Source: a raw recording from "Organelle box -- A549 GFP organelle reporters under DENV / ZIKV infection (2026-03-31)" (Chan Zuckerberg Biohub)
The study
Live A549 human lung adenocarcinoma cells, each well carrying one GFP-tagged organelle marker, were imaged in 3D every 6 h on a spinning-disk confocal, either uninfected (two replicate wells) or infected with Dengue or Zika virus. The collection allows organelles and cell form to be compared across these conditions.

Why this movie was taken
It is one of 17 uninfected control fields for this marker (wells A3 and B3); this one is from well A3. No virus was added. Left panel: GFP-tagged EEA1, a marker for early endosomes, as a maximum projection that may not span the cells' whole depth. Right panel: label-free phase of the same field, one plane. Four frames, at 0, 6, 12 and 18 h after the first frame; 0.352 µm per pixel. GFP is shown with gamma 0.7 and fixed contrast, and the brightest parts can saturate. Bleaching, drift and focus were not corrected. There is no nuclear or membrane channel. With 6 h gaps, cells can move, divide or detach unseen, and single endosomes cannot be followed. Fields of one well may overlap and are not independent replicates.

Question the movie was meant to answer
Without virus, how do the EEA1-GFP signal and the cells' number, shape and arrangement compare across the 18 h, and does anything change?

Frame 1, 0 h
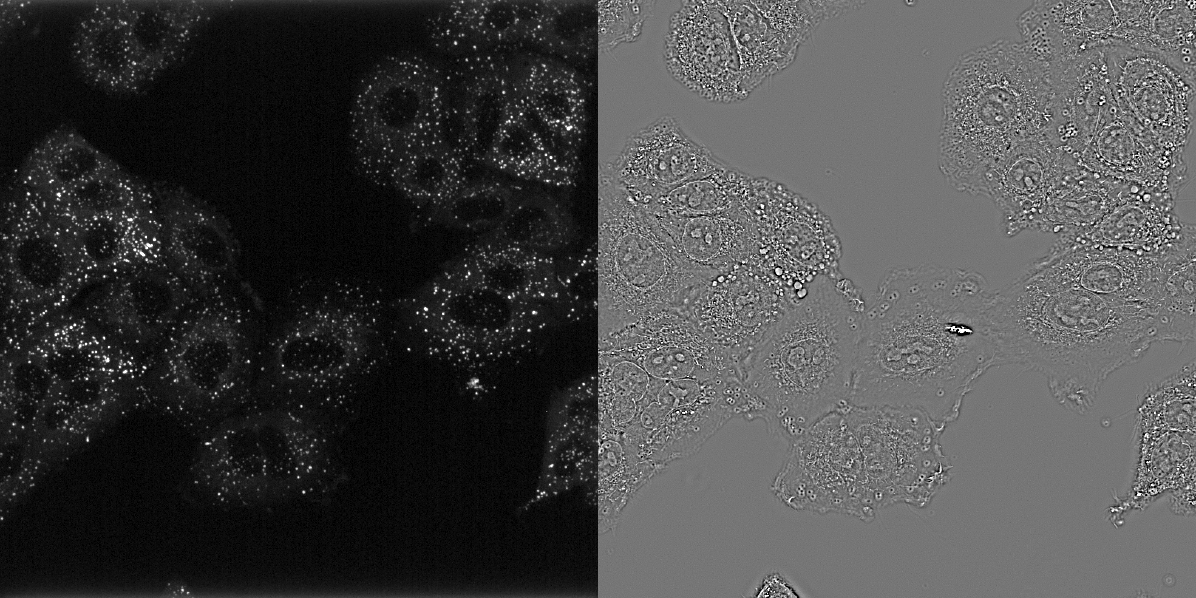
These A549 cells, a lung adenocarcinoma line with alveolar type II-like traits, are sorting what they take in through early endosomes. From other work, EEA1 is a long coiled-coil tether that binds Rab5-GTP and the lipid PI3P on these membranes, catching incoming vesicles so that they fuse. Cargo is then recycled to the surface or sent on toward lysosomes. Dengue and Zika viruses enter by endocytosis, so this virus-free field shows how much the compartment and the cells vary by themselves over 18 h.

Most cells are attached and spread: they form flat epithelial islands with bare substrate between them, thin lamellae at the free edges, and nuclei with clear nucleoli in phase. One granular cell on the free margin of the left island already carries small round bulges along its edge, so mild blebbing or stress may be present from the start without virus. EEA1-GFP marks many separate puncta throughout the cytoplasm over a faint haze, probably the unbound cytosolic pool. Nuclei exclude the haze, and the few puncta across them probably lie above or below in the projection. Cells differ: some hold dense, bright endosomes, including a cluster beside one nucleus in the left island, whereas neighbours, the bulging cell among them, have sparse, dim ones. Unequal expression of the tag or unequal endocytic activity could explain this. The larger refractile granules in phase may be lipid droplets or vacuoles; their identity is untested.

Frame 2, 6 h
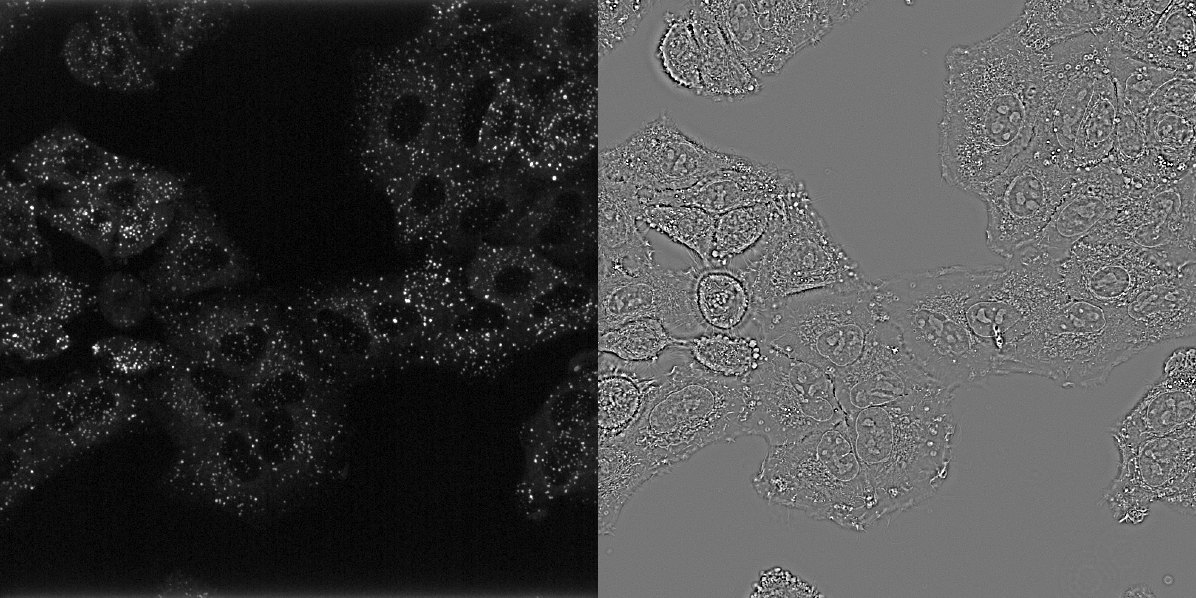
The cells are probably proliferating: the lower centre of the field now holds about five nuclei instead of three, and the central cell area that showed one clear nucleus now shows two. Division is the likely main source, though migration could contribute. In the left island, one cell has rounded up to about 17 µm with a sharp phase rim and fine retraction fibres, as A549 cells do when entering mitosis; another at the field edge looks similar. Detachment or stress could also explain this, since condensed chromosomes are not resolved.

Beside them lie two pairs of compact cells that look like recent daughters. One pair sits either side of a straight shared border where a single bright cell lay at 0 h; in the other, a thin bridge about 8 µm long still joins the two cells, probably late cytokinesis, although a stretched contact between neighbours could look alike. Very thin or bare areas separate these cells from the sheet. Both pairs carry dense, bright EEA1-GFP puncta, with a cluster where the bridge meets one cell; greater height adds to the density.

The central rounded cell instead shows diffuse EEA1-GFP with hardly any puncta. A dim cell occupied this area at 0 h with a similar haze but about twice the density of bright puncta, so EEA1 may have left its endosomes, unless they lie outside the projection. Elsewhere, endosomes remain scattered, slightly dimmer overall, which bleaching or focus could cause.

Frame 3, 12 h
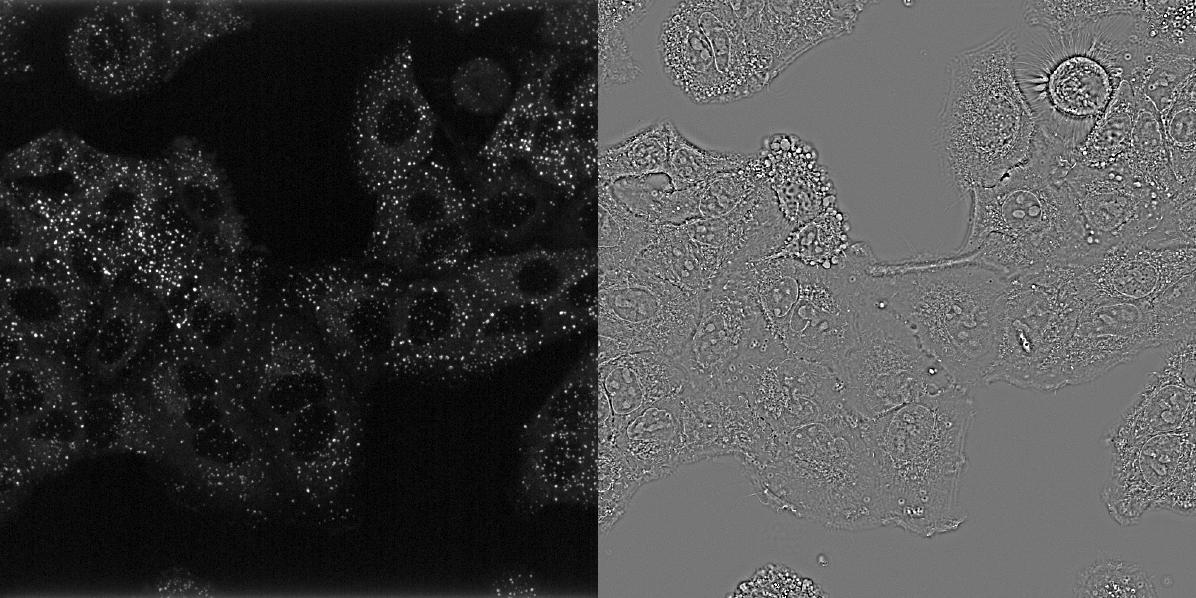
The left island has closed most of its internal gaps: cells that were compact at 6 h have respread into a nearly continuous sheet, probably by lamellae extending and re-forming contacts, with one small opening left near the upper margin. The rounded cell is gone; a spread, dim cell with sparse EEA1-GFP puncta now lies about where it was. It could be that cell, or a daughter, after mitosis, but detachment and filling by a neighbour remain possible.

In the right island another cell has rounded to about 20 µm, leaving thin or bare areas around it, with a fan of fine retraction fibres still anchoring it. That fits mitosis, but interphase cells losing adhesion also leave such fibres (PMC10165398), so it does not exclude detachment. Its EEA1-GFP is again diffuse with few puncta, although its haze is no weaker than in flat cells. This second example supports the idea that EEA1 leaves endosomes during rounding; in other cells, PI3P, which EEA1 binds, falls in mitosis as Cdk1 inhibits Vps34 (PMC7282624). The loss need not be complete, since EEA1-bearing vesicles are reported in the mitotic cytoplasm of another human line (PMC6163544), and puncta outside the projection could still explain it.

Flattened neighbours keep scattered puncta, and bright endosomes crowd a broad part of the left island. On that island's margin, where one cell bulged slightly at 0 h, two granular cells now carry many round bulges, some 2-3 µm across. They may be blebbing or stressed, even without virus.

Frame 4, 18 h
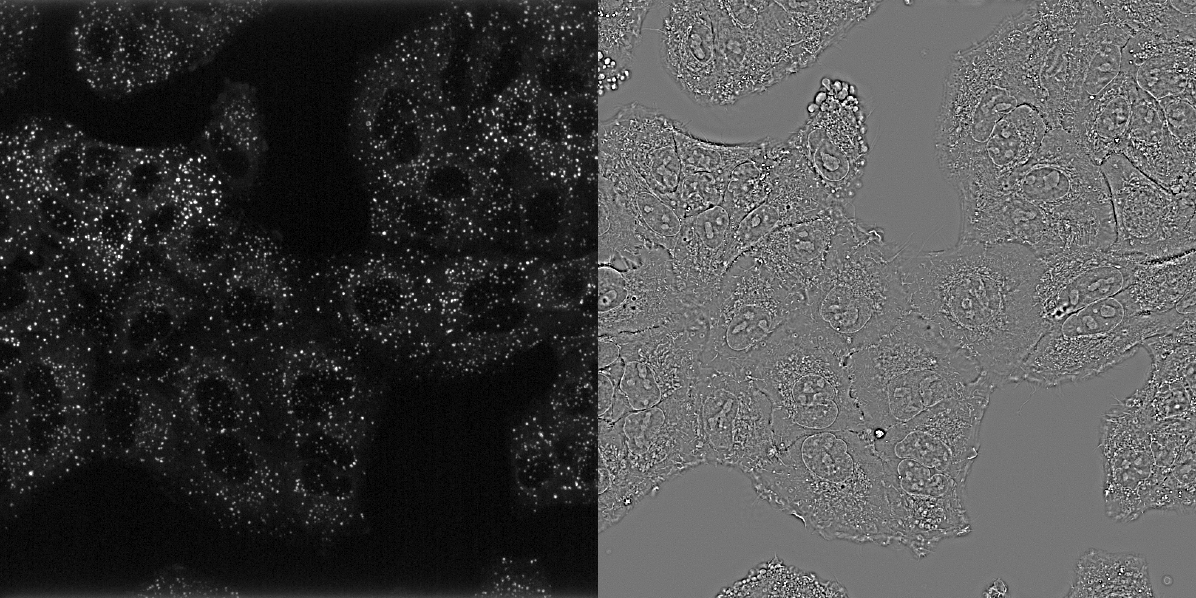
The sheets keep filling in, probably through division plus spreading: cells now cover roughly 73% of the field, against 67% at 12 h. In the right island the rounded cell and its retraction fibres are gone. Two neighbouring flat cells now occupy the site, their nuclei side by side and both with similarly sparse EEA1-GFP puncta. They could be its daughters, respreading and reloading EEA1 onto their endosomes, but loss with neighbours moving in remains possible. No similar rounded cell is now clear.

In the upper left island, small nuclei crowd together in compact cells. The brightest endosomes still cluster there in at least two neighbouring cells, one facing the free edge and one deeper in the island, probably because those cells moved or divided and kept high tag expression or endosome load. A granular edge cell now projects from the sheet with bulges at its tip, yet keeps a clear nucleus and EEA1 puncta, so it is probably stressed or blebbing rather than dead. A cluster of highly refractile spheres without matching EEA1 signal has appeared at the field's edge nearby; it could be a blebbing or dying cell only partly in view.

Over 18 h without virus, cell number, crowding and shape changed most. EEA1 stayed punctate and unequal between cells, with no steady dimming: bright puncta per cell area dipped slightly at 6 h and are now as dense as at the start or denser, which argues against cumulative bleaching.

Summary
A549 cells maintain early endosomes where, from other work, EEA1 binds Rab5-GTP and PI3P and tethers incoming vesicles for fusion and cargo sorting. At 0 h, flat islands carried scattered EEA1-GFP puncta, with marked differences between cells, and one edge cell already bulged slightly. By 6 h, more nuclei occupied the lower centre, which points to division, perhaps with migration. A left-island cell had rounded and showed diffuse EEA1-GFP, while two pairs of compact, puncta-rich cells, one pair still joined by a thin bridge, looked like recent daughters. By 12 h, most gaps around them had closed, probably by respreading, and a right-island cell had rounded on retraction fibres, again with diffuse signal. By 18 h, two flat neighbours with puncta covered that site and the sheets were more crowded. Mitosis followed by respreading is the likely cycle, but no division was followed and no lineage is certain. Bulging at the left island's margin was strongest at 12 and 18 h. Most cells kept a punctate endosome population throughout.

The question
This movie answers it partly. Cell number rose from about 30 to about 45-50 recognisable nuclei, and cover rose steadily from roughly 56 to 73% of the field. Shape and arrangement changed reversibly: rounded and compact cells at 6 h, respreading at 12 h, another rounded cell at 12 h that was gone at 18 h. EEA1-GFP stayed punctate, cytoplasmic and unequal between cells. Bright puncta numbered about 37, 32, 35 and 42 per 1000 µm² of cell area at 0, 6, 12 and 18 h, so there was no steady dimming; only rounded cells clearly lost the pattern. Depth and focus still limit intensity comparisons, and nuclei were counted by eye. Six-hour gaps hide divisions, losses and endosome dynamics. One field cannot represent all uninfected cells or show a virus effect.

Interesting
1. Two rounded cells (6 and 12 h) had diffuse EEA1-GFP with about 10-13 bright puncta per 1000 µm², against about 80-110 in the compact, probably newly divided pairs at 6 h. A rounded cell in the replicate uninfected well was also diffuse, and 6 h later two adjacent nuclei with bright puncta lay at its place. EEA1 may leave endosomes in mitosis, perhaps as PI3P falls (PMC7282624), and return before the daughters respread. Confidence is moderate: the rounded cells' haze argues against low expression alone, but puncta could lie outside the projection, and another human line retains some EEA1 vesicles in mitosis (PMC6163544). Test: image every few minutes with a DNA dye, a PI3P probe and full-depth stacks.

2. Bright endosomes stayed concentrated in the upper left island at all four times, at 6 h in a compact pair where one bright cell had been. Related cells may inherit high tag expression or endosome load. Confidence is low to moderate, since lineage is unknown and crowding adds depth. Test: track lineages, and compare total GFP with antibody-stained EEA1 and labelled transferrin uptake.

3. The left island's margin bulged slightly at 0 h and strongly at 12 h, and one bulging cell still had a clear nucleus and EEA1 puncta at 18 h. This could be sustained blebbing, stress or early extrusion; confidence is low, and whether it is the same cell is uncertain. Test: faster imaging with annexin V, a caspase reporter and myosin inhibition.

